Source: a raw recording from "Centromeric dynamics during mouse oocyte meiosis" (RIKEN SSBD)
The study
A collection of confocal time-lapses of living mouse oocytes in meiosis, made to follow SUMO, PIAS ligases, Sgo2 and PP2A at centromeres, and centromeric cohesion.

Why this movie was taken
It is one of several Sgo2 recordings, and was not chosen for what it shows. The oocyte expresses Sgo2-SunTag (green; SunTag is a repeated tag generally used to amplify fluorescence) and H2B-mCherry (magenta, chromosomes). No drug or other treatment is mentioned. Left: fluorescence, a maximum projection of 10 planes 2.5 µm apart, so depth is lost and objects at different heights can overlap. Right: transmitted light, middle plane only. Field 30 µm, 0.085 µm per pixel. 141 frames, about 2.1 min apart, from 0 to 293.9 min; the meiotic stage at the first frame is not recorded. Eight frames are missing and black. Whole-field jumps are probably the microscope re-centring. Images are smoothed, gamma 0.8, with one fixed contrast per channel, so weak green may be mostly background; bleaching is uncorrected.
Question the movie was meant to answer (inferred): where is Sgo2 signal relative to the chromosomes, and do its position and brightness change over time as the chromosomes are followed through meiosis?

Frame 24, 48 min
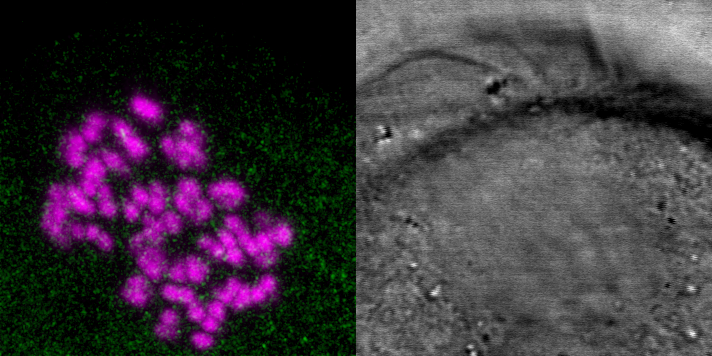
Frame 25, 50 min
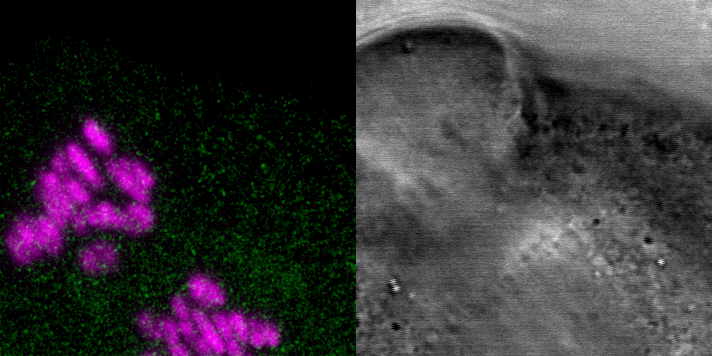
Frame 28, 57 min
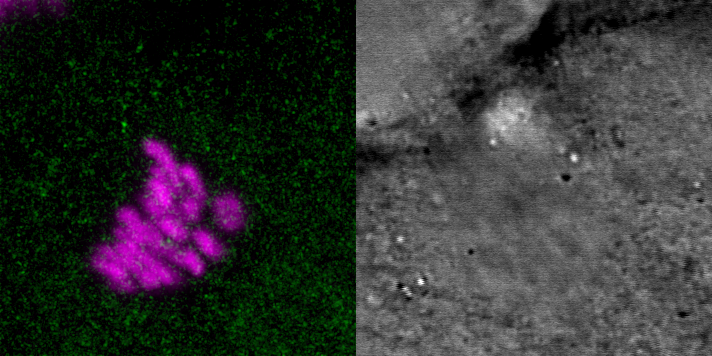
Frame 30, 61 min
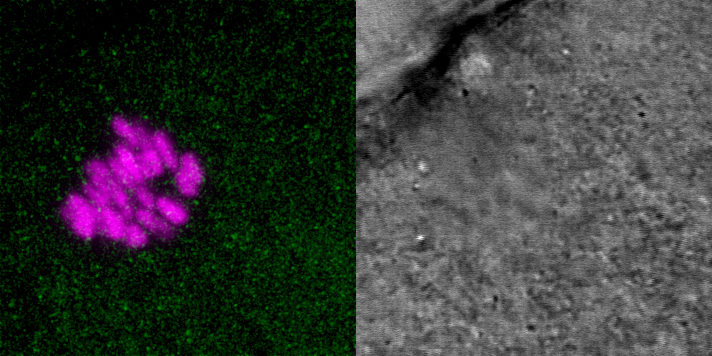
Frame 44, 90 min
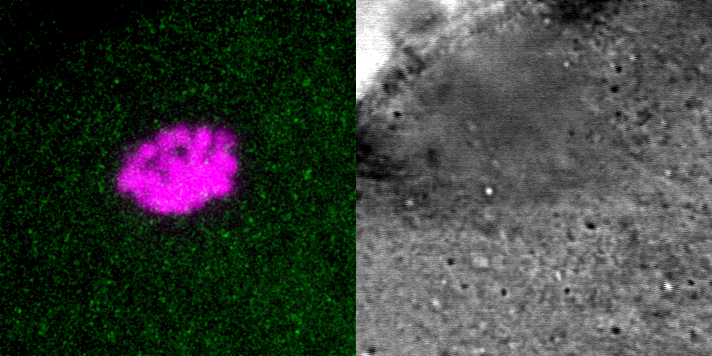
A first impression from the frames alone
Sgo2-SunTag leaves centromeres as homologues part, stays undetectable through the interval between the divisions, then reloads. Seen: about 30 detectable foci at 36-38 min fall to about 10 at 44 and 6 at 48 min. None is convincing at 50-90 min, and they are clear again at 130-134 min. Cytoplasmic reporter rises during the gap, so bleaching or lack of reporter does not explain it. Known: other work reports native Sgo2 beside kinetochores through telophase I in fixed oocytes, while spermatocytes lose and reload it. Inference: bound reporter is released within minutes of separase activation and centromeres lose their affinity until meiosis II. Either this is a real exchange or the tagged protein leaves earlier than the native one.

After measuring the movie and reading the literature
Centromere guardian fades between divisions, then returns
A tagged version of Sgo2, a protein that protects the glue holding sister chromosomes together, fades from mouse egg chromosomes as the first division begins, falls below detection for over an hour in the one movie that follows the egg's own chromosomes throughout, and then returns; this behaviour is already described in print.

Sgo2 recruits the phosphatase that keeps centromeric cohesin from being cut when homologous chromosomes part. Limits first: only 1 of 4 movies follows the egg's own chromosomes from loss to return, no centromere marker or raw planes exist to test for a weak residual pool, and the mechanism is not imaged.

The observation holds. In L19, about 30 foci sit on the bivalents at 36-38 min against 3 expected from noise; about 20 remain at 40-46 min, 12 at 48. Sampled frames from 50 to 126 min are near noise, apart from an ambiguous 8 against 4 at 52 min. Foci return from about 130 min and reach 37 by 153 min. Transmitted light shows that this set stays in the egg. Synthetic foci at half the metaphase I brightness were detected in 9 of 9 gap frames, at 40% in 6, at 20% in none; the real frames gave 0 of 9. So Sgo2 is undetectable, not proven absent.

Loss at anaphase occurs in 4 of 4 movies, each at its own time. In L12 and L8 foci vanish within three or four frames while chromosomes are spread. Synthetic foci at 20% would be seen there; real gap frames gave 0 of 6 in L8 but 1 of 5 in L12 and 2 of 8 in L14 above noise, so a residue is possible. Return is seen in L14 and L12, but their gaps were filmed on the polar body; L8 ends too early.

Bleaching does not fit: in L19 cytoplasmic reporter is steady during the fall and later rises. In L8 the cytoplasm also dims at anaphase, then recovers while foci do not. The maximum projection, smoothing and 8-bit display raise the noise floor and could hide weak foci; they are unlikely to create a fall locked to anaphase in four movies.

The best explanation is real displacement and re-recruitment. What removes Sgo2 is untested; agreement with separase activation is in time only, and release cannot be told from destruction.

It is not new. A 2025 paper states that most endogenous Sgo2 is displaced at meiosis I exit in mouse oocytes and recruited again towards metaphase II. A 2021 paper filmed fluorescent Sgol2 from GVBD to metaphase II (figure not seen). Spermatocytes do likewise. One oocyte study reports SGOL2 beside kinetochores up to telophase I. The file, labelled FigS2A, probably belongs to Ding et al. 2018 (reference), which I did not read.

What is left is two-minute timing, and a by-eye hint in two movies that the polar body reloads less.

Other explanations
1. Bleaching or lack of reporter: about 2%. In L19 cytoplasmic green is steady during the fall, rises later, and foci return brighter. The temporary cytoplasmic fall in L8 is not bleaching, because it recovers.
2. Foci hidden by packing, 2.5 µm plane spacing, depth or projection noise: about 3-5% as the whole cause. For: the maximum projection raises the noise floor, and L19 cannot show foci below 40-50%. Against: foci vanish in L8 frames 117-121 and L12 67-71 while chromosomes are separately visible. It can still hide a residual pool.
3. Wrong chromosome set followed: excluded for L19 by transmitted light; true for the gap in L14 and L12; which set is kept in L8 after frame 121 was not established, but both sets had already lost foci by frames 118-120.
4. Tagged protein leaves earlier or more fully than native Sgo2: 10-15%. One paper reports SGOL2 beside kinetochores to telophase I; another says most endogenous Sgo2 is displaced at meiosis I exit.
5. Partial rather than complete loss: compatible with the data. Residual below about 40-50% in L19 and below about 20% in L8 would not be seen; single positive gap frames in L12 (1 of 5) and L14 (2 of 8) could be such a residue.

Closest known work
Nearest, opened: PMC12436617: mouse oocytes; most endogenous Sgo2 is displaced from pericentromeric chromatin at meiosis I exit and recruited again at high levels towards metaphase II (citing Gryaznova 2021, Mengoli 2021); it adds that very low, undetectable Sgo2 and/or the SUMO pathway (Ding 2018) may keep cohesion. Same result. Left over here: two-minute live timing only.
PMC8013787, Mengoli 2021 (opened): mNeonGreen-Sgol2 filmed every 5 min from GVBD to metaphase II (Fig EV5A). The caption suggests the figure covers this interval; figure not seen, and passages read discuss only meiosis II.
PMC8629431, Ogushi 2021 (opened): SGOL2 maximal beside co-oriented kinetochores from MI to TI in mouse oocytes; the opposing result.
PMC2652116 (opened): mouse spermatocytes; SGOL2 disappears at telophase I/early interkinesis and reloads before meiosis II. Same kind, other sex.
PMC5612927 (opening seen in search only): Bub1 and Mps1 kinase activity needed for Sgo2 localisation in meiosis I; possible mechanism.
PMC9656630 and PMC7072534 (opened): reviews; no description of the gap in the passages read.

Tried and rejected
A first focus count with a low fixed threshold was mostly noise (chromatin count near or below expected in L19 and L14) and was replaced by a higher threshold plus spike-in. Loss beginning before homologues part: withdrawn for L19, since the 40-min brightness is within the earlier range. Late fall in L12 (frames 137-141): the bright egg set was leaving the field. Weak rise in L14 at about 128-150 min: polar-body set. Scattered late chromosomes in L19 as early sister separation: foci often lie between paired bodies and the projection does not allow a count; not claimed.

